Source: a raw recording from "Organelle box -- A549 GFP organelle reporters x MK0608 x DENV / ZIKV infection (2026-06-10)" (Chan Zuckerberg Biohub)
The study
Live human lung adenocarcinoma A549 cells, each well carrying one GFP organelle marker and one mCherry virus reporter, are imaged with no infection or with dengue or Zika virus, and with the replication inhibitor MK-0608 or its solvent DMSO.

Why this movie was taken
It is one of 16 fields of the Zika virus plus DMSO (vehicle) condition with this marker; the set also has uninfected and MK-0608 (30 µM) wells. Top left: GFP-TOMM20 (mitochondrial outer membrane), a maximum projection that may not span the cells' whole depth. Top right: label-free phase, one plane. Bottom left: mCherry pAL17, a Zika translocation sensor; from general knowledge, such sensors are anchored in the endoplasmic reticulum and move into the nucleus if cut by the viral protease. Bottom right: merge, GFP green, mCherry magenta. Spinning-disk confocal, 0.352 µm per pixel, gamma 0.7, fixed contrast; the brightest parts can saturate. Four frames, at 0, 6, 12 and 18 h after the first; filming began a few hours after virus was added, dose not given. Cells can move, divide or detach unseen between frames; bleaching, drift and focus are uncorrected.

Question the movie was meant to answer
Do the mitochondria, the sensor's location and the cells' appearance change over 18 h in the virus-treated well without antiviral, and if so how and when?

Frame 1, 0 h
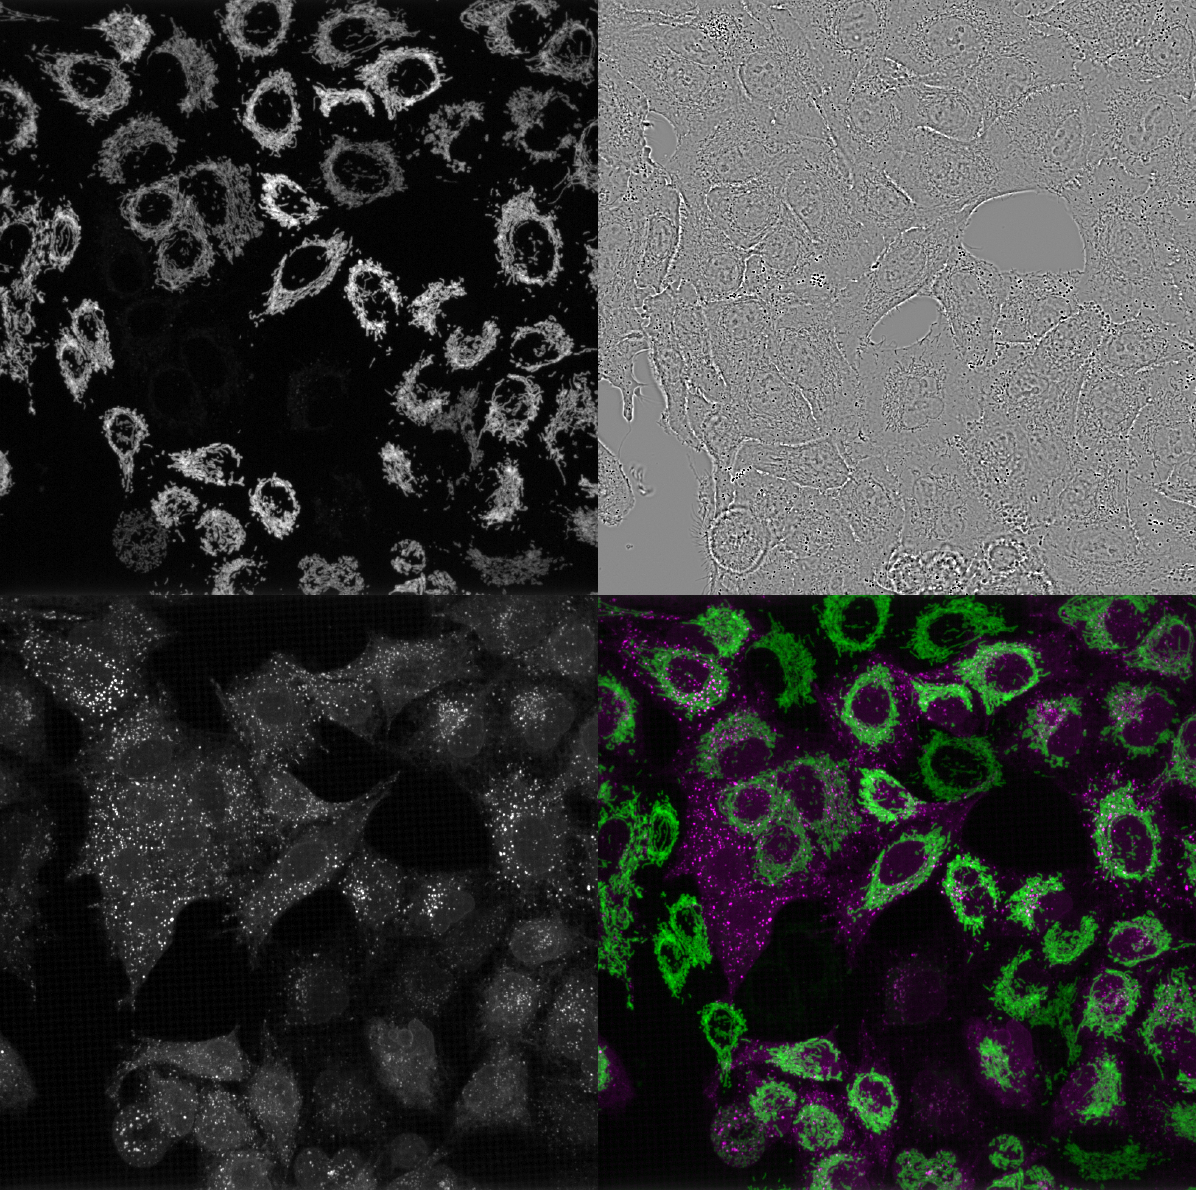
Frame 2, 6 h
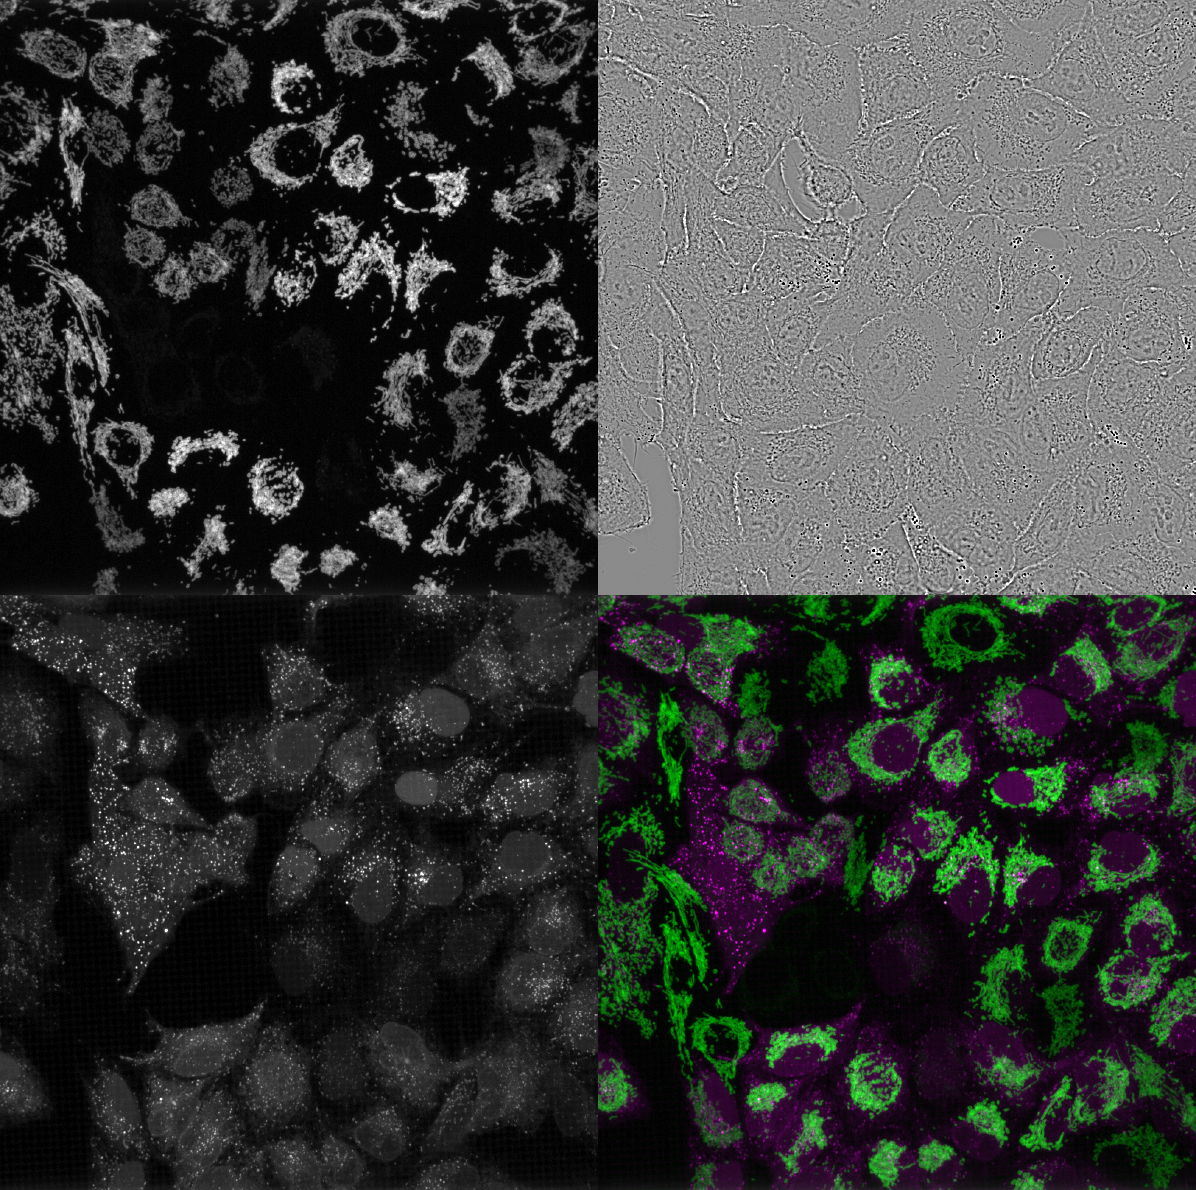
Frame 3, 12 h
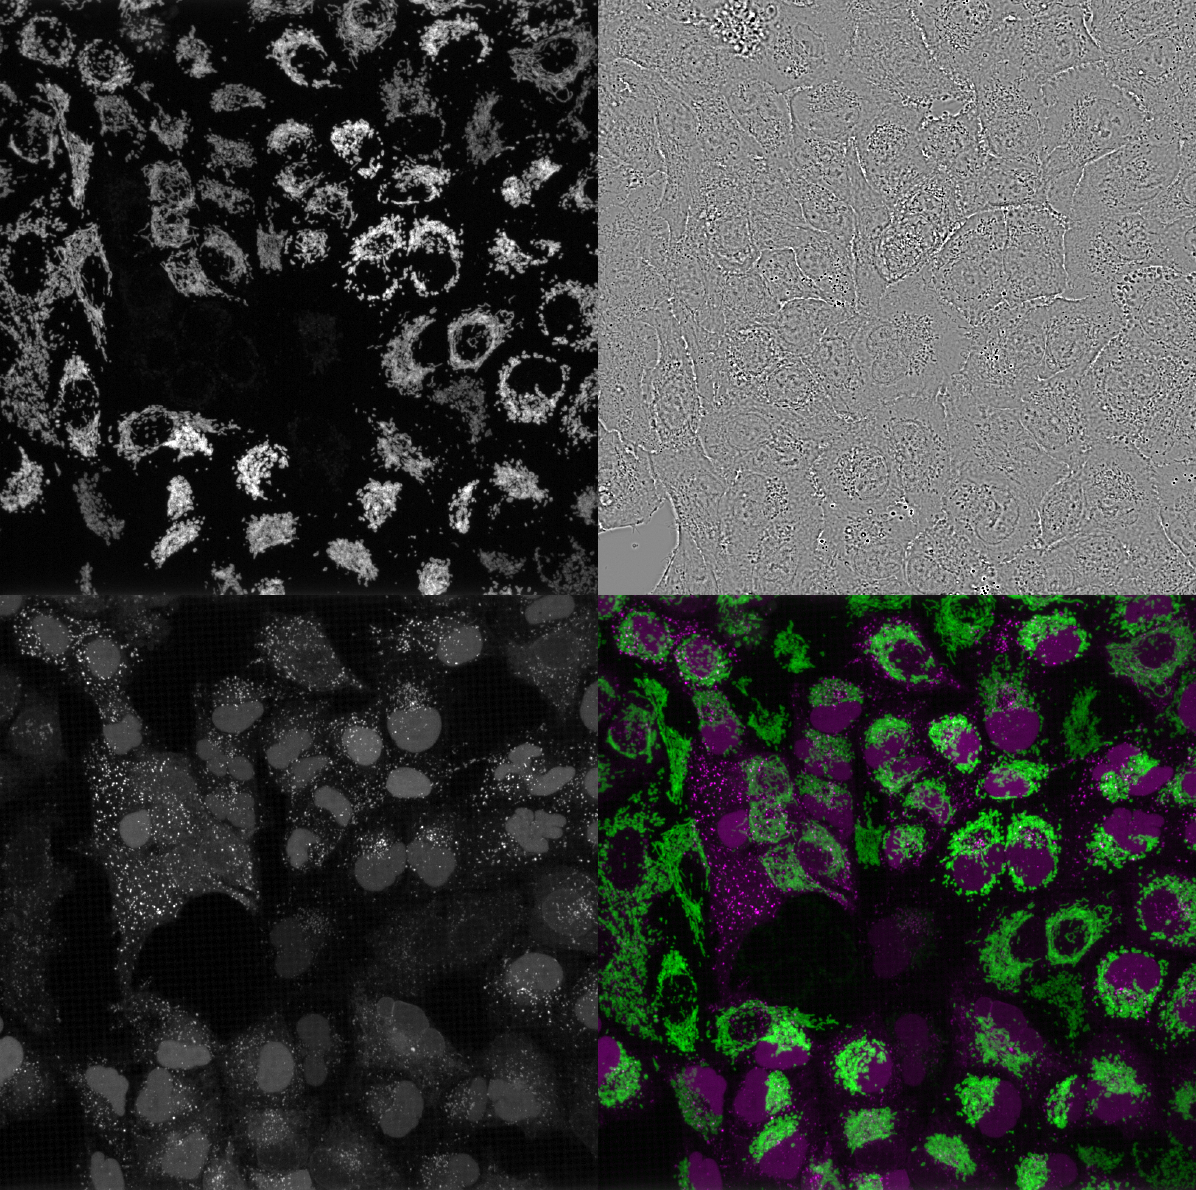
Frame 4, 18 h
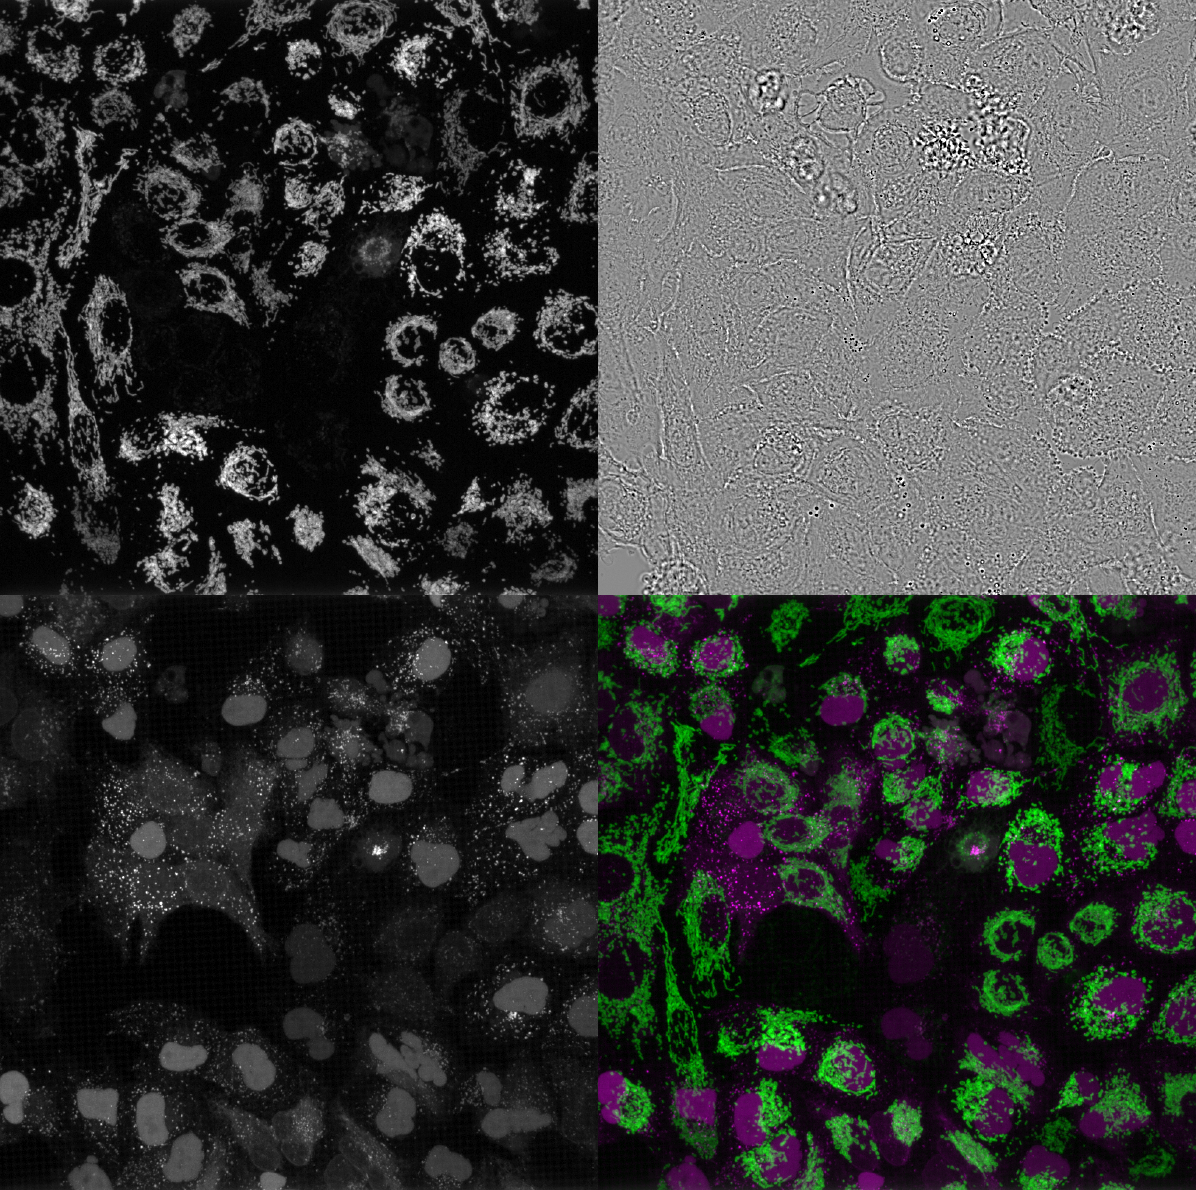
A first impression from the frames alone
Dying cells keep or lose the freed sensor, suggesting two death routes or two stages. Seen: at 18 h the upper-middle lobed bodies still hold diffuse pAL17 and structureless TOMM20. The collapsed cell to their lower right has no filled nucleus, only a tight knot of puncta inside a target-like ring of hazy TOMM20. Known: soluble protein is retained in early apoptotic bodies and escapes when the plasma membrane is permeabilised, while aggregated or vesicular protein can stay. Inference: the first cells may be apoptotic with intact membranes. The second may have died lytically, or reached secondary necrosis, losing free mCherry and keeping only the puncta. If so, pAL17 may also report membrane rupture, and dead cells would drop out of a count of infected nuclei.

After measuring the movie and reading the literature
Dying infected cells keep different amounts of sensor
Of three Zika-treated cells that died between two frames, two broke into lobes and kept about 60% of their spread-out red sensor signal, while one collapsed and kept about a third plus a bright knot; one such cell cannot show whether it died by a different route or was just at a later stage.

The tests that would separate two death routes from two stages (a membrane dye, a caspase reporter, frames minutes apart, z-stacks) cannot be run on this record, so the interpretation stays undecided.

At 12 h three neighbouring positions held cells with nuclei filled by freed sensor. At 18 h all three were dying or dead. Two had broken into lobes. The third, probably the left half of a touching pair, was a round body with a knot of sensor puncta inside a ring of TOMM20 signal. The first reader saw these forms correctly.

The claim that the collapsed cell kept only puncta is wrong. With the display gamma undone, it still has a smooth mCherry body of about 13-20 units round the knot; larger lobes are 17-22 and sampled live nuclei 42-58. Against its likely parent, with puncta capped, it kept 30-35% of its diffuse signal; the two lobed cells kept 57-64%. Ten automatically matched nuclei, taken as live, in four fields of the well kept 65-151%. So the collapsed cell's loss is outside that range, while the lobed cells' loss lies at its edge. The contrast is about twofold, one cell against two.

Some measurements go against a clean split. A simpler sum that includes the knot gave 50% against 58% and 61%. Two other granular bodies in the same field are dimmer in diffuse sensor than the collapsed cell; their parents are uncertain and may have had little sensor. The lobed cells are not uniformly structureless in TOMM20. Projection could also contribute: GFP is a maximum projection and mCherry's is not stated, so brightness is not total content.

Diffuse-sensor bodies judged to be dying appear in three of three other fields of the well, the full collapsed form in none. By eye I noticed no lobed bodies in two control fields, but the automatic detector failed, so this is not a rate.

The likeliest reading, by inference, is one course of death caught at different degrees of leakage. Two routes, or a depth effect, remain possible.

No paper accompanies the record. The nearest opened work already uses loss of a soluble probe beside a retained mitochondrial one to tell necrosis from apoptosis; a Zika protease reporter in A549 cells shows death after translocation; and Zika causes LDH release and GSDME cleavage in A549 cells. What remains is small: unequal sensor retention in three cells. None of the three would score as a filled nucleus at 18 h, whether or not their membranes ruptured, so counts of filled nuclei could miss such cells.

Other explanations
1. Two routes, apoptosis for the lobed cells and lytic death for the collapsed one (about 15%). For: 1 flattened, blistered body with faint GFP strands in its old footprint and retention far below the live range. Against: 1 cell only, about a third of diffuse sensor still there, full form in 0 of 3 sister fields.
2. Geometry, projection or sampling (about 25%): GFP is a maximum projection and the mCherry projection is not stated; a maximum or one plane does not measure total content, so a flattening or rising body can change apparent retention without leakage. For: dead bodies look out of plane in phase and one in C_5_3 at (160,188) has GFP without clear mCherry. Against: the collapsed mask is smaller than its parent's (1325 vs 2281 px), so simple in-plane dilution does not explain it; depth remains open.
3. Breakdown or quenching of the sensor without rupture (about 5%): untested.
4. Bleaching as sole cause: rejected for the collapsed cell, since 10 matched nuclei kept 0.65-1.51; for the lobed cells a live-like loss is nearly in range.
Haze in both channels may include autofluorescence or freed GFP; unresolved.

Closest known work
Nearest: PMC5253725 (opened, passages): a soluble FRET probe is lost on membrane permeabilisation while mitochondria-targeted DsRed is kept, separating apoptosis, primary and secondary necrosis; a 30-45 min interval is said to be sufficient. Same principle; differs in drug-treated cells and no virus sensor.
PMC5850402 (opened, passages): ZIKV NLS-GFP protease reporter in live A549 cells every 10 min. Same: translocation, then death (over 50% dead within 16 h); nuclear signal can weaken, ascribed to expression or stability. Differs: death called from DIC; in the passages read, signal loss is not used as a rupture readout.
PMC9381041 (opened, passages): ZIKV causes GSDME cleavage, LDH release and pyroptotic morphology in A549 among other lines; caspase-3/8 tests in JEG-3. Differs: population assays.
PMC5216131 and PMC8720079 (abstracts only): GSDME/DFNA5 in secondary necrosis. PMC8007970 (abstract only): ZIKV necroptosis in astrocytes.
Left as new: only that a Zika translocation sensor is kept unequally by dying cells (1 against 2).

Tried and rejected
A phase-texture detector meant to count dead cells failed: 12-61 hits per frame in every field including controls, so no death rates are given. The raw box sum (50/58/61% kept) shows almost no contrast; it includes knot and background, so the capped, background-subtracted version (0.30-0.35 vs 0.57-0.64) was preferred, but the size of the contrast depends on that choice. Automatic matching gave only 10 nuclei in 4 fields; nearest-position matching can pair wrong cells, and these were not checked one by one. The C_5_0 knot body was rejected as a second collapsed cell (diffuse median 24.9, GFP near background). Parents of the other dying bodies could not be assigned securely, so their retention was not measured.

